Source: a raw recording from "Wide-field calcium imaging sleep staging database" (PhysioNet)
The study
A collection of widefield GCaMP recordings from 12 mice at 16.81 Hz, divided into 10 s epochs that the authors scored as wake, NREM, REM or artefact, for work on sleep staging. This is one recording of many.

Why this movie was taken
It shows the whole dorsal cortex of live mouse Ms4; the front of the brain appears to be up. Grey level reports the GCaMP calcium signal as processed by the authors: mid-grey is baseline, white +1.3%, black -1.3%; outside the brain is black. Single cells are not resolved. The minute was picked to hold a change of state if there was one, not for what it looks like. Scored states, per 10 s: awake, NREM, awake, NREM, NREM, NREM. No stimulus is stated. It covers 0 to 60 s in 504 frames, each the mean of 2 (about 0.12 s per frame). Enlarged 4-fold; scale not recorded. One contrast serves the whole movie. The whole-brain mean appears to have been removed, so activity shared by all regions is hidden and regions can look opposed. GCaMP line and preparation are not stated.

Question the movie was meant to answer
Does the pattern of cortical calcium activity differ between epochs scored as awake and as NREM sleep, and if so, where and how?

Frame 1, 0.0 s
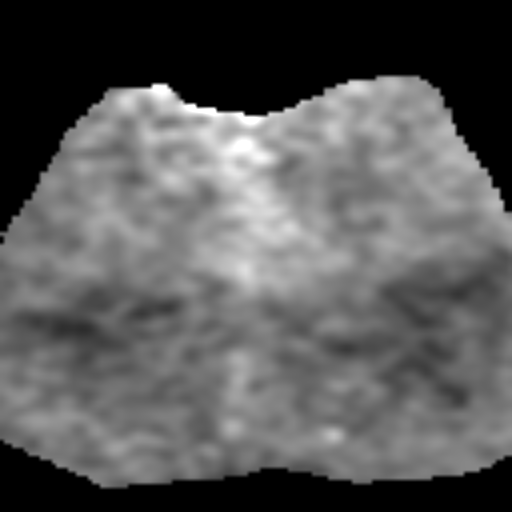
The dorsal cortex of a live mouse fills this view, with frontal and motor areas toward the front, somatosensory areas along the flanks, and parietal, retrosplenial and visual areas behind. When neurons fire, calcium enters them and GCaMP brightens, so each point pools the activity of many cell bodies, dendrites and axons. Thalamic input and long-range connections, including callosal fibres between mirror-image areas, tie regions together. In other work, brainstem, hypothalamic and basal forebrain modulators keep the waking cortex depolarised and its activity locally varied; in NREM sleep their drive falls, and neurons alternate between shared silent and active periods, producing large slow waves. This minute tests whether such a change appears as the scored state moves between awake and NREM.

The mouse is now in an epoch scored awake. Calcium is modestly above the brain-wide mean along the frontal midline, probably in medial motor and cingulate cortex, and below it in a band across posterior somatosensory and parietal cortex on both sides. Elsewhere the differences are small and patchy. With the shared signal removed, the dark band means relatively less activity, not silence. Its thin branching streaks on one side suggest some residual blood-vessel signal. One frame cannot establish the state.

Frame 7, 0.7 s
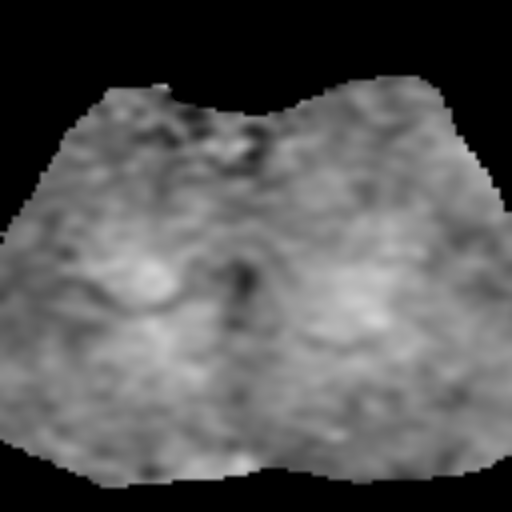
The balance of activity shifts from the frontal midline to paired lateral regions within this awake epoch. The medial frontal excess persists for about half a second as the posterior band weakens, then gives way quickly. By 0.7 s calcium is relatively high in both hemispheres, probably over limb and trunk somatosensory cortex and adjoining parietal cortex, while the central midline is relatively low.

The near-mirror pattern suggests that callosal connections or shared thalamic input recruit the two sides together. A small body movement could supply such input, but behaviour is not shown. With the brain-wide mean removed, the midline decrease may be only a smaller rise than elsewhere. Part of it may also be vascular or from brain motion, since it lies near the midline sinus and curved vessel-like lines and mottling at the frontal edge change at the same time. One such shift does not separate waking from NREM.

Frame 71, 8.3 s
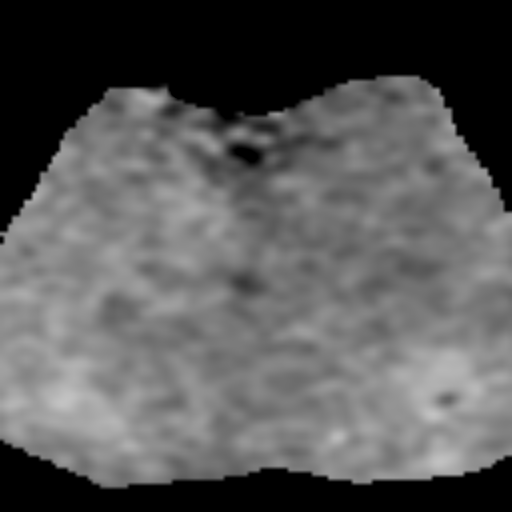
The awake cortex keeps redistributing its activity over seconds, without settling into one pattern. The paired somatosensory and parietal rise grows by 2.0 s into a strong band across both hemispheres, while the right frontolateral cortex and the posterior edge are relatively low. It fades over the next second or so. By 4.5 s the balance has reversed, with the midline relatively high and the right posterior cortex low; a weaker lateral excess returns by 5.8 to 7.0 s. At 8.3 s regional differences are small, apart from modest posterolateral excesses on both sides, probably in or near lateral visual cortex.

Callosal and thalamocortical loops probably recruit these paired areas, perhaps with movement or whisking, which is not shown. The narrow midline strip swings from strongly high to strongly low along the path of the sagittal sinus, so blood volume or brain motion now looks a likelier main cause than neurons there. The flat map at 8.3 s does not mean quiet: a rise shared by all areas would be hidden.

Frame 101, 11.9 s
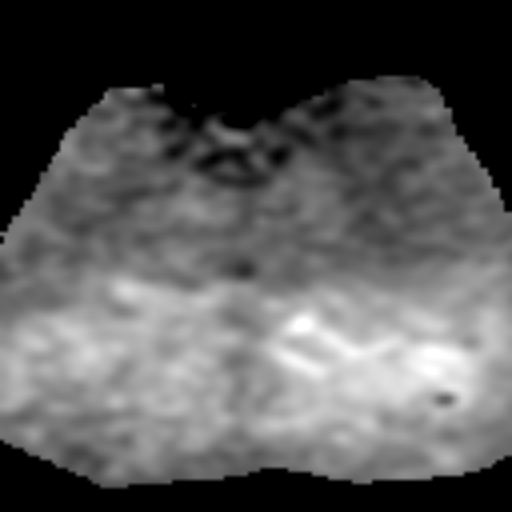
The cortex divides into a relatively active back and a less active front, a shift already under way before the scored state changes from awake to NREM at 10 s. Right visual cortex has climbed steadily from about 0.2% below the mean at 5 s. The excess spreads by 9.5 s, and by 10.1 s covers parietal and visual cortex on both sides at up to 0.6%, while motor and anterior somatosensory cortex fall below the mean. Left visual cortex drops below the mean at 11.0 s while the right holds, then the whole band strengthens and extends forward by 11.9 s.

Slowly falling modulatory drive could let posterior thalamocortical and callosal networks become active together while frontal networks lag or fall silent. A build-up over several seconds fits such a drift better than a single slow wave, and no clear travelling front shows here. The sharp branching lines in the right posterior cortex suggest that a blood-volume change contributes. A bilateral band also appeared during waking, so this pattern alone does not mark NREM.

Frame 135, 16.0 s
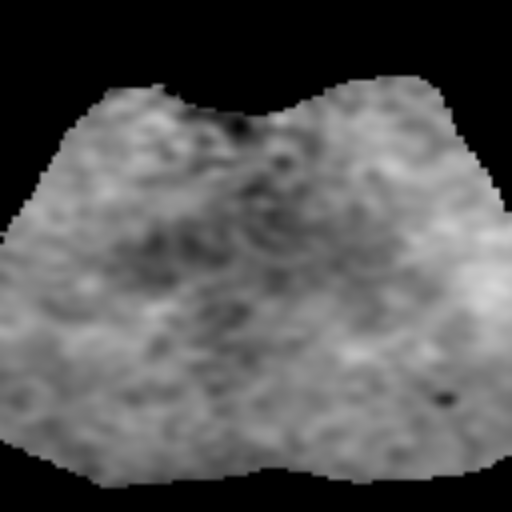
The front-back split of the cortex breaks down within the NREM epoch, but in pulses rather than smoothly. The posterior excess weakens and narrows by 13.2 s as frontal cortex recovers on both sides, strengthens again at 14.0 s, then fades and is largely gone by 16.0 s. Meanwhile the relative low gathers into paired patches, probably over limb somatosensory and adjoining motor cortex. By 16.0 s it is a weaker central low, with the right lateral cortex still high.

The pairing again suggests that callosal or shared thalamic drive couples the hemispheres. The posterior excess has now lasted about 5 s, longer than I said earlier and too long for a single NREM slow wave. It could be a slow drift in modulatory tone with briefer bouts of activity on top. But the vessel-like streaks in the right posterior cortex strengthen and fade with the band, so blood-volume change probably contributes. The flatter map does not mean NREM has ended, since synchronous slow waves shared by all areas would be hidden.

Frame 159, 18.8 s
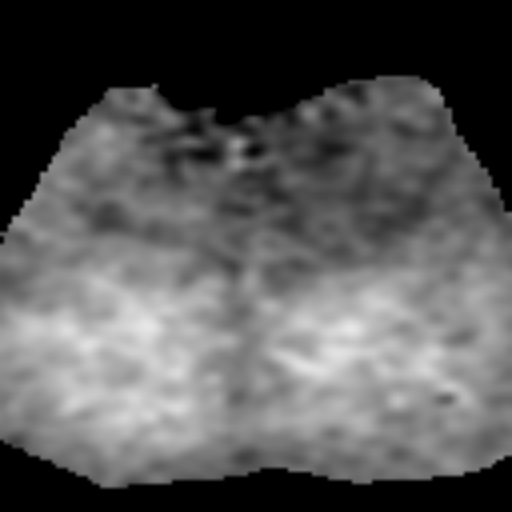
The NREM cortex adds brief bouts of activity on top of its posterior excess. Until 16.9 s a central relative low persists, probably over limb somatosensory and motor cortex, with the right lateral cortex high. By 17.4 s parietal and visual cortex on both sides have risen together while frontal cortex falls below the mean. Left visual cortex dips at 17.5 to 17.7 s, rises again at 17.8 s and is back near the mean by 18.1 to 18.4 s. The next bout peaks at 18.8 s, reaching further forward, with the deepest relative low in right frontal cortex.

Left visual cortex swings by about 0.5 to 0.6% each time while right parietal cortex stays above the mean, so the bouts ride on a slower excess, as expected for drifting modulatory tone. Peaks 0.4 and 1.0 s apart fit alternation between active and silent periods, probably synchronised by thalamocortical and callosal loops, but set no regular rhythm. Each rises within half a second, fast for blood volume, and the first is smooth and lacks vessel-like streaks, which favours neurons. A sharp streak in the last suggests some vascular or motion contribution.

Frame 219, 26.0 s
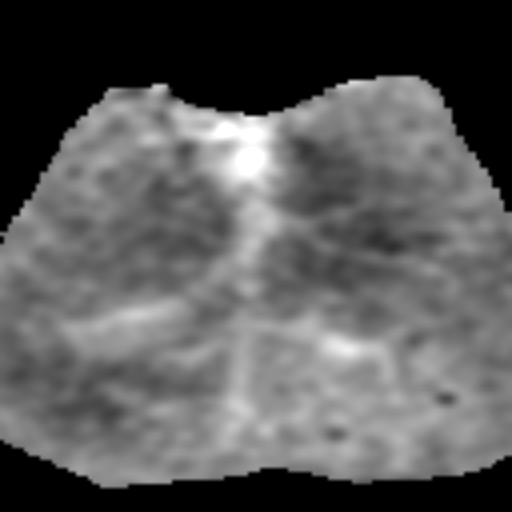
The cortex keeps its posterior excess, with brief visual bouts, for about five seconds into the epoch scored awake, then abruptly reorganises. Left visual cortex is low from 19.6 to 20.2 s; then both visual areas rise at 20.5, 21.7 and 24.2 s, for about half a second each. Parietal and posterior somatosensory cortex strengthens to about 1% near 25 s, while cortex just in front, probably limb somatosensory and motor, falls well below the mean, mostly on the right. The posterior excess then collapses, and by 26.0 s only narrow streaks remain, and the frontal midline, low almost continuously since 5.5 s, is strongly high.

The 20 s label thus brings no visible change, so the mouse may have stayed asleep until a brief arousal near 25 s, with modulatory drive returning. A flicker of the posterior margin at 24.6 s hints at movement just before. In other mice, cortical blood volume rises in NREM and quickly returns to baseline on waking (PMC7758068), which could darken and then brighten the sagittal sinus, so the midline excess need not be neuronal. Bright foci in fixed places also suggest vessels.

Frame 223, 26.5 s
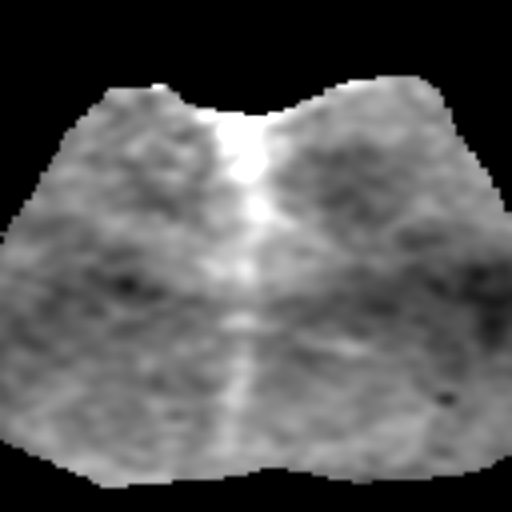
The awake-scored cortex completes the reversal that began by 26.0 s: posterior somatosensory cortex, just relatively active, is now among the least active areas. Its paired bright streaks fade over about a quarter of a second, and by 26.2 s a relative low appears there, joining across both hemispheres by 26.5 s and deepest in right lateral cortex, probably whisker somatosensory. Motor cortex beside the midline recovers, though a right frontal low persists, and the frontal midline excess broadens.

This layout resembles the awake pattern at 0 s, in stronger form, so medial frontal cortex may be recruited again as modulatory drive returns, while somatosensory areas rise less or fall. That would fit a brief arousal, but a single recurrence does not establish a waking signature. The saturated wedge, the midline line that dims and returns within a quarter second, and curved ripples beside it at 26.4 s suggest that brain motion, perhaps from a body movement, contributes strongly.

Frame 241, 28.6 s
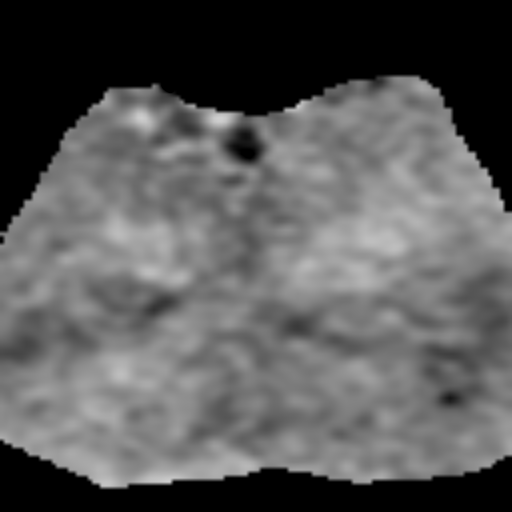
The awake-scored cortex moves its relative activity from the frontal midline into paired areas farther out, then loses most regional contrast. A curved band rises in both hemispheres by 27.2 s, just in front of the lateral low. It becomes paired patches, probably limb somatosensory and adjoining motor cortex, that last to 28.6 s, while the right frontal low fades. The lateral somatosensory low deepens on both sides until about 27.6 s, then weakens quickly.

These central areas were well below the mean at 22 to 25 s, so this may be a rebound, or renewed limb input with arousal, shared through callosal or thalamic connections. The patches are smooth and paired, which favours neurons. Dark streaks along the edge of the low suggest a vascular part there. The midline excess shrinks over about 1.5 s, then a sharp dark spot replaces it within a third of a second, so sinus blood volume or motion now looks likelier than the medial frontal recruitment I proposed.

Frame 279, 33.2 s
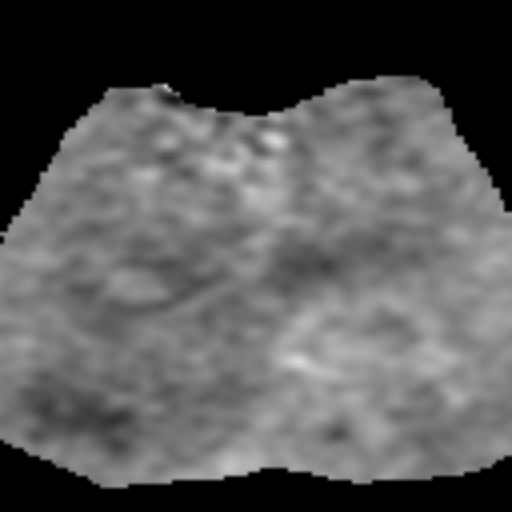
The cortex crosses from the awake-scored into the NREM-scored epoch at 30 s without an abrupt switch. Left visual cortex rises briefly, and alone, at 28.9 s. By 29.3 s the posterior half is mildly below the mean and the front mildly above, the reverse of the earlier posterior bouts; this contrast spans the boundary and nearly disappears by 30.9 s. By 31.6 s somatosensory cortex is strongly low on both sides while visual cortex and a patch near the central midline are high. The right low largely fades by 32.4 s. Visual cortex then rises on both sides at 32.6 to 32.8 s, the left slightly ahead, as motor cortex falls. By 33.2 s left visual cortex has dropped below the mean while right parietal cortex stays high.

The paired low could be a shared silent period, ending sooner on the right, and the visual rise a brief active period that only the left follows with silence; in other work, NREM silent periods can be local. Unequal sensory input or arousal could also separate the hemispheres. Vessel-like streaks suggest some blood-volume signal. Because a similar somatosensory low occurred near 27 s, it now looks unreliable as the waking layout I suggested at 26.5 s.

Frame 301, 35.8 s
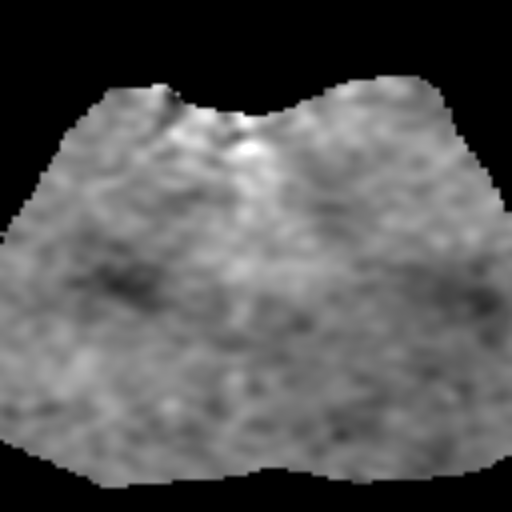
The NREM-scored cortex loses its right parietal excess by 34.6 s but keeps left visual cortex relatively quiet for longer. Paired relative lows form beside the frontal midline, probably in motor cortex, then weaken. Left visual cortex stays 0.3 to 0.4% below the mean for most of 33.0 to 35.6 s, recovering only for moments near 33.8 and 34.4 s, while its right counterpart stays nearer the mean. By 35.8 s that low has lifted, and compact lows lie in lateral somatosensory cortex on both sides, the left one where calcium was relatively high at 33.2 s.

The left visual low outlasts a single typical silent period, so it may be a run of local ones with brief recoveries, only loosely coupled to the other hemisphere through callosal or thalamic input. The somatosensory lows are not mirror images, the right one lying much farther from the midline, so they may also be separate local fluctuations. The frontal midline stays relatively high throughout, now in a NREM epoch, so that feature does not mark waking here; its mottling and changing bright spots along the sinus again suggest blood volume or motion. Synchronous slow waves would remain hidden.

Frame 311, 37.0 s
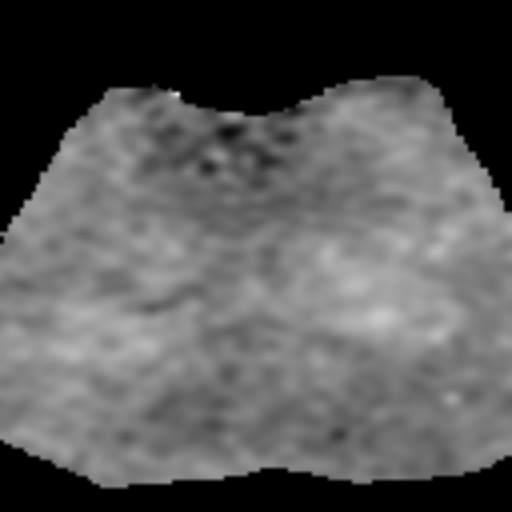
The NREM cortex produces a brief, strongly one-sided burst of activity in left posterolateral cortex, probably visual. A weak excess there at 36.0 to 36.1 s is gone at 36.4 s, when posterior cortex is relatively low on both sides. Left visual cortex then becomes strongly high by 36.6 s, contracts to a posterolateral focus at 36.7 s and has lost its excess by 37.0 s, while its right counterpart rises only weakly. Parietal and posterior somatosensory cortex is then mildly high on both sides.

A smooth event lasting under 0.6 s favours neurons over blood volume, and probably reflects a local active period that callosal or thalamic links failed to share fully. The later, more anterior excess could mean forward spread, but no continuous front is visible.

The left somatosensory low narrows to a vessel-like streak, weakening my local silent-period reading. The frontal midline turns low with shifting dark spots, again suggesting motion or sinus blood.

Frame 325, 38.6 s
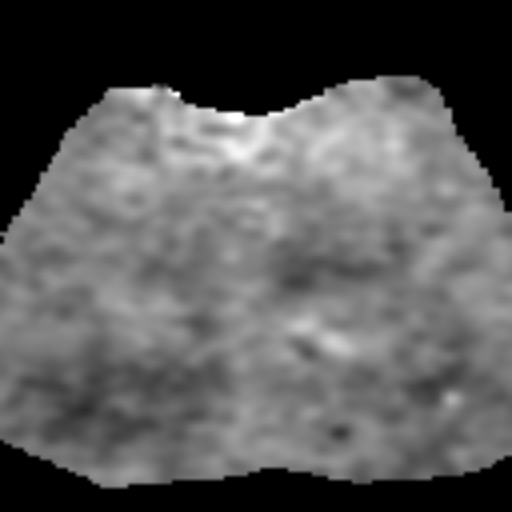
The NREM cortex shifts its relative activity from back to front in steps over about a second. The mild parietal excess moves backward by 37.2 s into a smooth band over parietal and visual cortex on both sides while frontal cortex is low; this weakens the forward spread I suggested at 37.0 s. By 37.6 s the band is gone and left visual cortex, the site of the recent burst, is below the mean, where it stays to 38.6 s except for a recovery at 38.1 s. Parietal cortex rises again on both sides at 38.0 to 38.2 s, to about 0.6% on the right, and frontal cortex is then high on both sides by 38.3 s.

Left visual neurons may have ended a shared active period and fallen silent while right visual cortex stays nearer the mean, so the silence looks local rather than common to the back of the brain. Frontal networks then become active just after a second parietal rise, though removing the mean could exaggerate this opposition. A central low, probably limb somatosensory or motor cortex, lasts about 1 s, stronger on the right. Streaked right parietal foci and frontal midline mottling suggest vessels or motion there.

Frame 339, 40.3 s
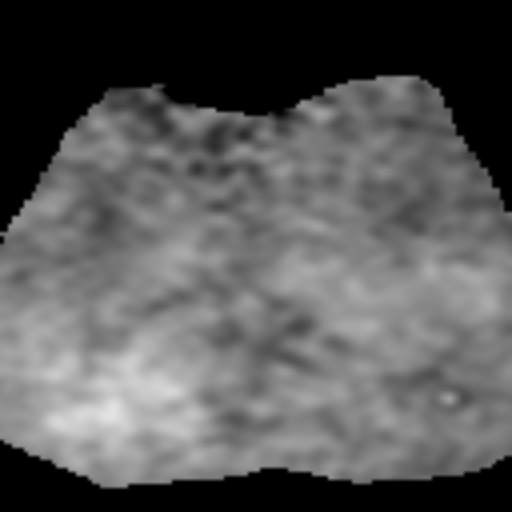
The NREM cortex now passes its relative activity from front to back over about 1.1 s, the clearest candidate so far for a travelling wave. The frontal excess fades by 38.9 s, then returns much more strongly at 39.2 s, mostly on the right, as parietal and visual cortex fall on both sides. The right-sided excess then moves to lateral somatosensory cortex by 39.7 s and slightly farther back by 40.1 s. Left visual cortex rises by 40.1 s and is strongest at 40.3 s, when frontal cortex is low.

In other work, NREM slow waves often spread from front to back as active neurons recruit their neighbours through corticocortical connections. Here the left side shows no continuous path, so separate areas rising in sequence would also fit. The posterior low at 39.2 s spares the midline strip over the sinus, which favours a neuronal silent period. Frontal midline mottling still suggests motion or sinus blood. The 40 s boundary joins two NREM epochs, so no scored change explains this.

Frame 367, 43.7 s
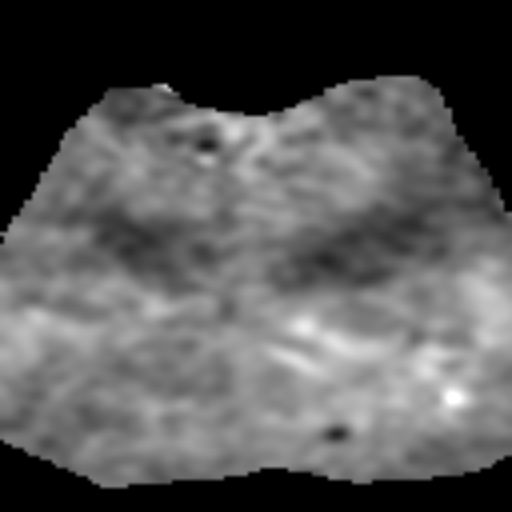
The NREM cortex answers the left visual excess with a paired frontal rise, loses contrast for about half a second, then builds a new paired pattern in steps. Within 0.3 s motor cortex goes from slightly low to about 0.5% high on the right and 0.4% on the left at 40.6 s, while parietal cortex falls; this fades by 41.0 s, and contrast is weak from 41.3 to 41.7 s. Visual cortex rises on both sides at 41.9 to 42.1 s and more strongly at 42.7 s, with frontal cortex low. By 43.1 s the left visual excess has ended, a right motor patch has risen, and a low lies behind it. At 43.7 s the low is paired across probable limb somatosensory and adjoining motor cortex, stronger on the right.

Because frontal activity now follows visual activity, alternation between two groups of areas fits these seconds at least as well as the front-to-back wave I suggested, and removing the mean exaggerates it. The broad, bilateral central low may be a silent period shared through callosal or thalamic links, but a similar layout at 22 to 25 s was scored awake. Right parietal streaks, dark at 40.3 s and now bright, and a compact posterolateral spot suggest blood-volume change or motion.

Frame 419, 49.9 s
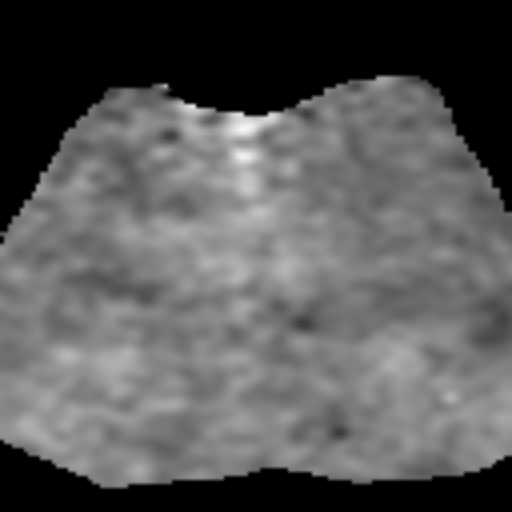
The NREM cortex holds paired activity in posterior somatosensory and parietal areas for about three seconds, with a brief left visual burst on top, then loses most regional contrast. The central low weakens by 44.7 s, though less on the right. From 45.4 to 48.5 s lateral somatosensory cortex, probably whisker areas, stays about 0.4 to 0.6% high on both sides; the excess fades by 48.8 s and is essentially gone at 49.9 s. Left visual cortex jumps to about 0.65% at 47.2 to 47.4 s as frontal cortex falls, barely shared on the right, and is 0.4 to 0.5% low by 48.0 s. Central lows, probably limb somatosensory or motor, deepen again beside the midline.

The broad, smooth pairing favours neurons coupled by thalamic or callosal input, but it is sustained, too long for one slow wave. The visual burst, over within 0.4 s, fits a local active period followed by silence, incompletely passed across the callosum. Similar somatosensory bands at 2 and 22 to 25 s were scored awake, so this layout does not separate states. A right parietal focus, bright at 43.7 s and dark now, and the midline line along the sinus again suggest blood volume or motion.

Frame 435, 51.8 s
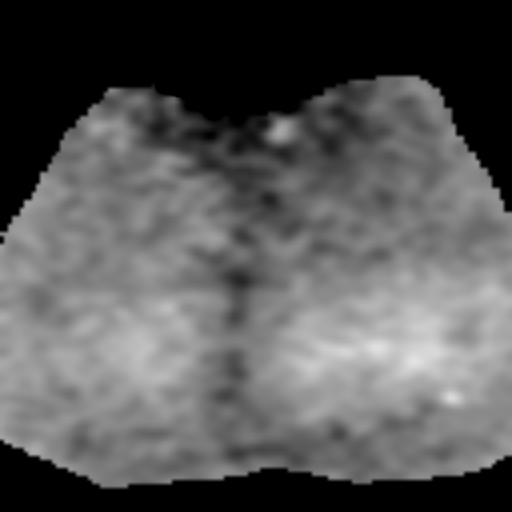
The NREM cortex breaks a quiet-looking second with a rapid bout of posterior activity whose centre then moves between hemispheres and forward. Until 50.8 s contrast is weak, apart from a brief paired somatosensory low near 50.5 s. By 51.2 s parietal and visual cortex are high on both sides and frontal cortex is low. At 51.4 s the left posterolateral visual focus persists while the right side weakens. By 51.8 s that focus is gone, right posterior somatosensory and parietal cortex is strongly high, with a weaker left counterpart, and the posterior edge is low.

The smooth rise within 0.4 s favours neurons entering an active period together through thalamocortical or callosal drive. The later forward shift could be a wave recruiting neighbouring areas, but separate bouts would also fit. It runs opposite to the candidate at 40.3 s, so no single direction dominates here.

The dark line along the sagittal sinus and the fixed right posterolateral spot probably reflect blood volume or motion.

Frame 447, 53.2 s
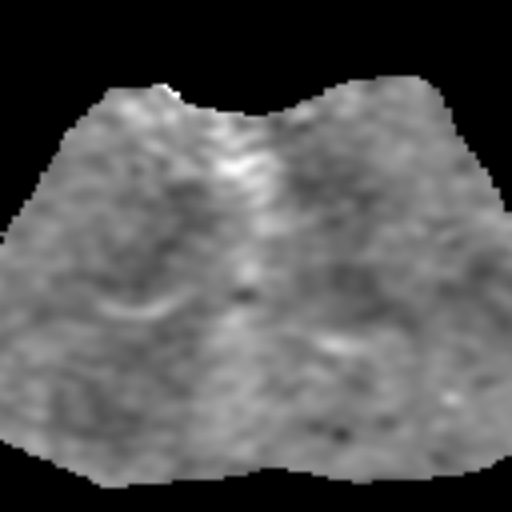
The NREM cortex lets its right-sided posterior bout subside, then loses the front-back split within about a quarter of a second. Right posterior somatosensory and parietal activity dips at 52.0 s and recovers in place, without moving farther forward. A mild excess covers parietal and visual cortex on both sides by 52.7 s and is largely gone by 53.2 s, which weakens the forward wave I suggested at 51.8 s. Left visual cortex is low at 52.0 to 52.4 s and again at 53.2 s, on either side of this shared rise, perhaps as local silent periods. Motor cortex becomes low on both sides by 52.7 s, more on the right, so callosal or thalamic links may couple a frontal silence to posterior activity, though removing the mean exaggerates such opposition.

The midline reverses from low to high, most strongly at the front, with ripples that favour motion or sinus blood over medial frontal firing. Fine streaks in right and left parietal cortex outlast the broad excess, suggesting vessels.

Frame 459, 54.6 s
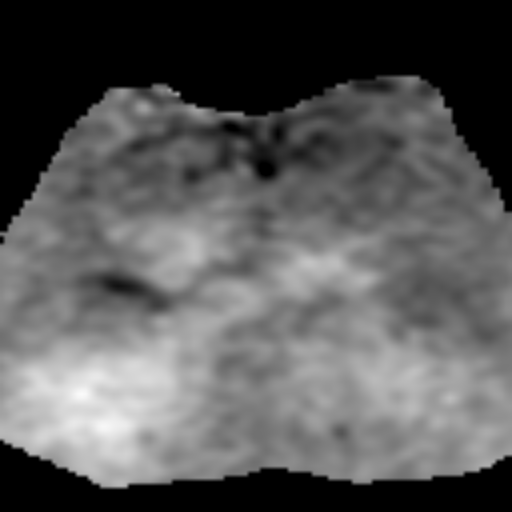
The NREM cortex splits into alternating zones, with lateral somatosensory areas relatively quiet while visual and central areas become active in pulses. A lateral low, probably whisker somatosensory, appears by 53.4 s, is strongest at 53.7 to 54.2 s, and has weakened by 54.6 s. Visual cortex rises on both sides by 53.9 s, dips at 54.2 s, then surges by 54.6 s, mostly on the left. Central patches, probably limb somatosensory and adjoining motor cortex, also peak at 53.9 s, weaken, and are paired by 54.4 s as frontal cortex falls.

The two visual pulses, about 0.7 s apart, are smooth and fast, which favours neurons entering brief active periods through shared thalamic or callosal input, shared unequally the second time. The lateral low could be a regional silent period. Similar layouts occurred near 28 s (awake) and 31.6 s (NREM), so this one does not separate states.

The sharp left parietal streak, just bright and now dark, suggests a vessel or motion. So does the frontal midline's abrupt reversal to dark spots.

